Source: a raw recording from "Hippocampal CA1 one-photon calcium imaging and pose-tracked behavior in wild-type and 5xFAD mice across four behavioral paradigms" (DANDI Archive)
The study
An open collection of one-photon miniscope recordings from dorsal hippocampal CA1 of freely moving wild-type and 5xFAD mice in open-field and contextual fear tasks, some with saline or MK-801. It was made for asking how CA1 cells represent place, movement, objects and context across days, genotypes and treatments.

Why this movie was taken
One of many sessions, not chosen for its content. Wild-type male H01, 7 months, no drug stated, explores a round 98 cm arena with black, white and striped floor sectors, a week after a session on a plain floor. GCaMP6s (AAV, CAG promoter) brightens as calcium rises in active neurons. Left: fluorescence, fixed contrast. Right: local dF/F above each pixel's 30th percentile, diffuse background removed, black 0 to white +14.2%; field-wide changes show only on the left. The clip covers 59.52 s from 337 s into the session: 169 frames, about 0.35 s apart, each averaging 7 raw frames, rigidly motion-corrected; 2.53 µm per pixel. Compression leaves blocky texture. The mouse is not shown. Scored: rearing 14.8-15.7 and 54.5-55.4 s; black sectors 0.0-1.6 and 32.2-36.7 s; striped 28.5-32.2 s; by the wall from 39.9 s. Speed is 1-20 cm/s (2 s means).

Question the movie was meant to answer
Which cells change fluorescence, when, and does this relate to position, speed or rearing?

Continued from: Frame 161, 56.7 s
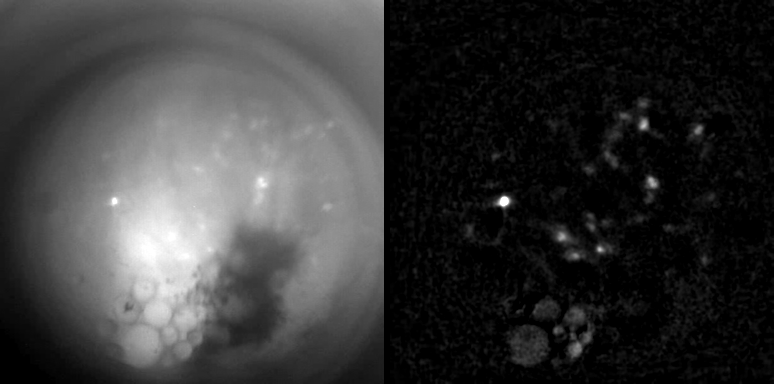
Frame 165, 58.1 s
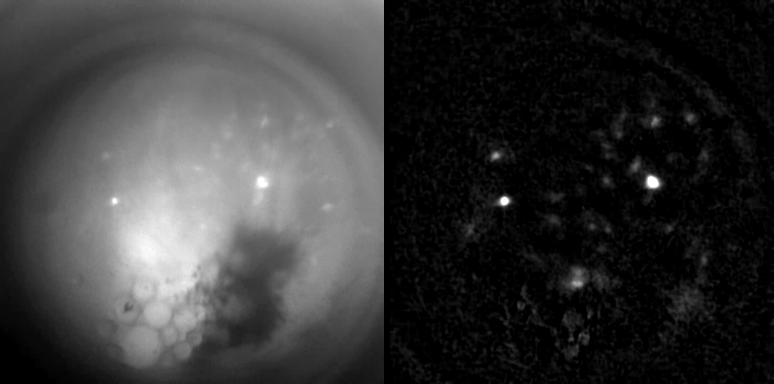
CA1 activity condenses from a scattered central group onto two strong cells, with the mouse still by the wall and averaging 18 cm/s. The persistent central-right cell, already strong at 57.0 s, reaches the display ceiling by 57.4 s and stays there to 58.1 s, probably through a strong burst with further spikes. The cell just above it rises at 57.4-57.7 s and then weakens while it stays bright, so the two probably fire separately. Meanwhile the central cells fade in turn, the left pair first, and the upper far-left cell emerges by 57.4 s.

The lower far-left cell stays bright while the mouse keeps running, but its curved line is much weaker by 58.1 s. Calcium can clear faster from a thin neurite than from a soma, though a focus shift could also hide it, because the bubbles dim and the lens rim appears then.

A new compact source, apparently double, flares above the bubbles at 58.1 s without a scored rear. It lies about 70 µm from the source that was active before and during the rear, which is now dark, so it is probably another cell or pair of cells and does not show the earlier one firing again.

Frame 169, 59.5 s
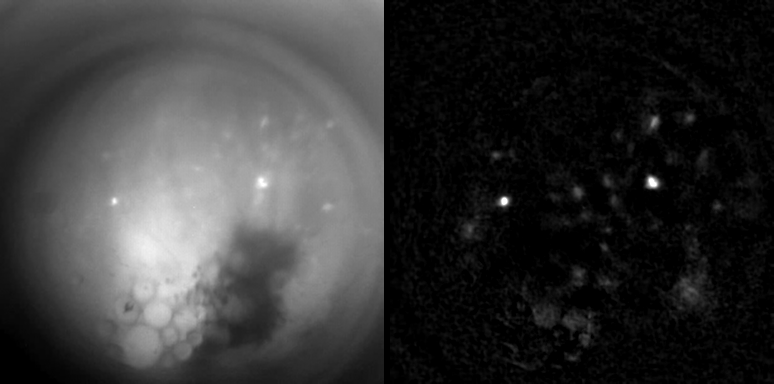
CA1 activity winds down in several cells while a small central group begins to rise, with the mouse still by the wall and no rear scored. The persistent central-right cell weakens only slightly from its peak, so slow GCaMP6s decay, probably with further spikes, carries its signal. Its upper neighbour is nearly gone by 59.2 s, again suggesting separate firing, and the upper far-left cell fades over about 1 s. Two or three central cells emerge weakly by 59.2 s and persist.

The lower far-left cell dims by 58.8 s and is bright again at 59.5 s, probably from new spikes, with the mouse averaging 9 cm/s. Its curved line stays faint here, but across the minute the line rises and falls with the soma, so a neurite remains the best reading.

The new source above the bubbles loses most of its signal by 59.2 s and does not rebound when the bubbles brighten at 59.5 s, which favours a real cellular transient over the optical shift. The patch near the right edge strengthens diffusely, so neuropil or out-of-focus light could explain it.

Across the minute, no cell clearly tracks floor pattern or rearing, but the lower far-left cell does follow speed: it is bright in 84% of frames above 9 cm/s and in about 10% below 5.5 cm/s. Place and internal sequences remain unresolved without the mouse's path.

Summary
Dorsal CA1 represents experience through sparse, changing groups of active neurons. Bursts admit calcium and brighten GCaMP6s, whose slow decay outlasts firing. Throughout this minute, activity passed between small groups of cells with staggered timing. The central-right cells led at 0.7-3.5 s, a cluster at the dark patch's edge peaked at 13.8-14.9 s, and left-of-centre cells joined around the first rear (14.9-15.6 s). Right-side cells dominated before and during the striped visit (26.9-29.4 s), then the central-right cluster on black (32.6-34.4 s). Activity thinned from 36.8 s, recovered only partly at 40-42 s, stayed sparse while the mouse was nearly still by the wall, and returned when it ran again from about 56 s. One far-left cell switched on and off with running for most of the minute. Some cells gave single brief transients, while others were renewed repeatedly, probably by fresh bursts. Bubble brightening and moving edges show that some shared rises may not be purely neuronal.

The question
Partly, and most clearly for speed. The lower far-left cell followed the mouse's 2 s mean speed (correlation 0.75, well above any of 81 sources after time-shifting speed): bright in 84% of frames above 9 cm/s and in about 10% below 5.5 cm/s, with one exception near 45 s. In this mouse's session a week earlier, what appears to be the same cell was again silent in the slowest stretch and more weakly tied to speed (0.45). A few others, including the upper far-left cell, showed weaker links that barely exceed chance. Rearing is not a general driver: a left-of-centre cell brightened within a frame of the first rear (14.9 s), yet peaked again at 16.7 s, after it ended, and the main cells around the second rear (54.5-55.4 s) were already active. The upper-right cell fired before the striped floor and again at entry, while another rose just after entry and faded before exit (29.1-30.8 s). Central-right cells fired both on and off black (0.7-3.5, 32.6-36.1, 57.4-59.5 s). Floor alone therefore explains none of these cells. Place remains untested without the path, but cells still took turns at 1-2 cm/s (16-20 and 42-56 s), where place-field crossings are an unlikely cause.

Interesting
1. The lower far-left cell combines running-linked firing with thin processes spreading sideways (9.2, 21.3, 31.2, 56.0 s). The curved line's brightness follows the soma's (correlation 0.90), and a similar line leaves it in the earlier session. This fits an interneuron with horizontal neurites: in other work, 64% of CA1 parvalbumin and 57% of somatostatin interneurons rise with running speed (PMC10808551), and horizontally oriented oriens/alveus interneurons show spreading dendritic calcium signals during locomotion (PMC6428725). Confidence is fairly high for a neurite and moderate for an interneuron, because pyramidal cells can also follow speed. Two-photon imaging with interneuron labels could test it.

2. Adjacent cells brighten in turn, as at 34.4-35.1 s. Neighbours may have different inputs or place fields, or compete through local inhibition. Separate timing is fairly certain; the mechanism is not. Demixed traces aligned to the path over many laps would test tuning, and silencing interneurons would test competition.

3. Most cells quieten from 36.8 s and stay sparse until the mouse runs again, apart from a partial return at 40-42 s when it ran at 16 cm/s. The quiet began before the bubbles brightened, and cells came back at 40.0 s while the bubbles were still bright, so bubble light does not explain it. Slowing alone is not enough either, since many cells were active at 1-2 cm/s at 16-20 s. A change of population state is possible, with moderate confidence that the lull is neuronal; small tissue shifts near 51-52 s cannot be excluded. A calcium-insensitive reference fluorophore and simultaneous hippocampal field recording could separate them.

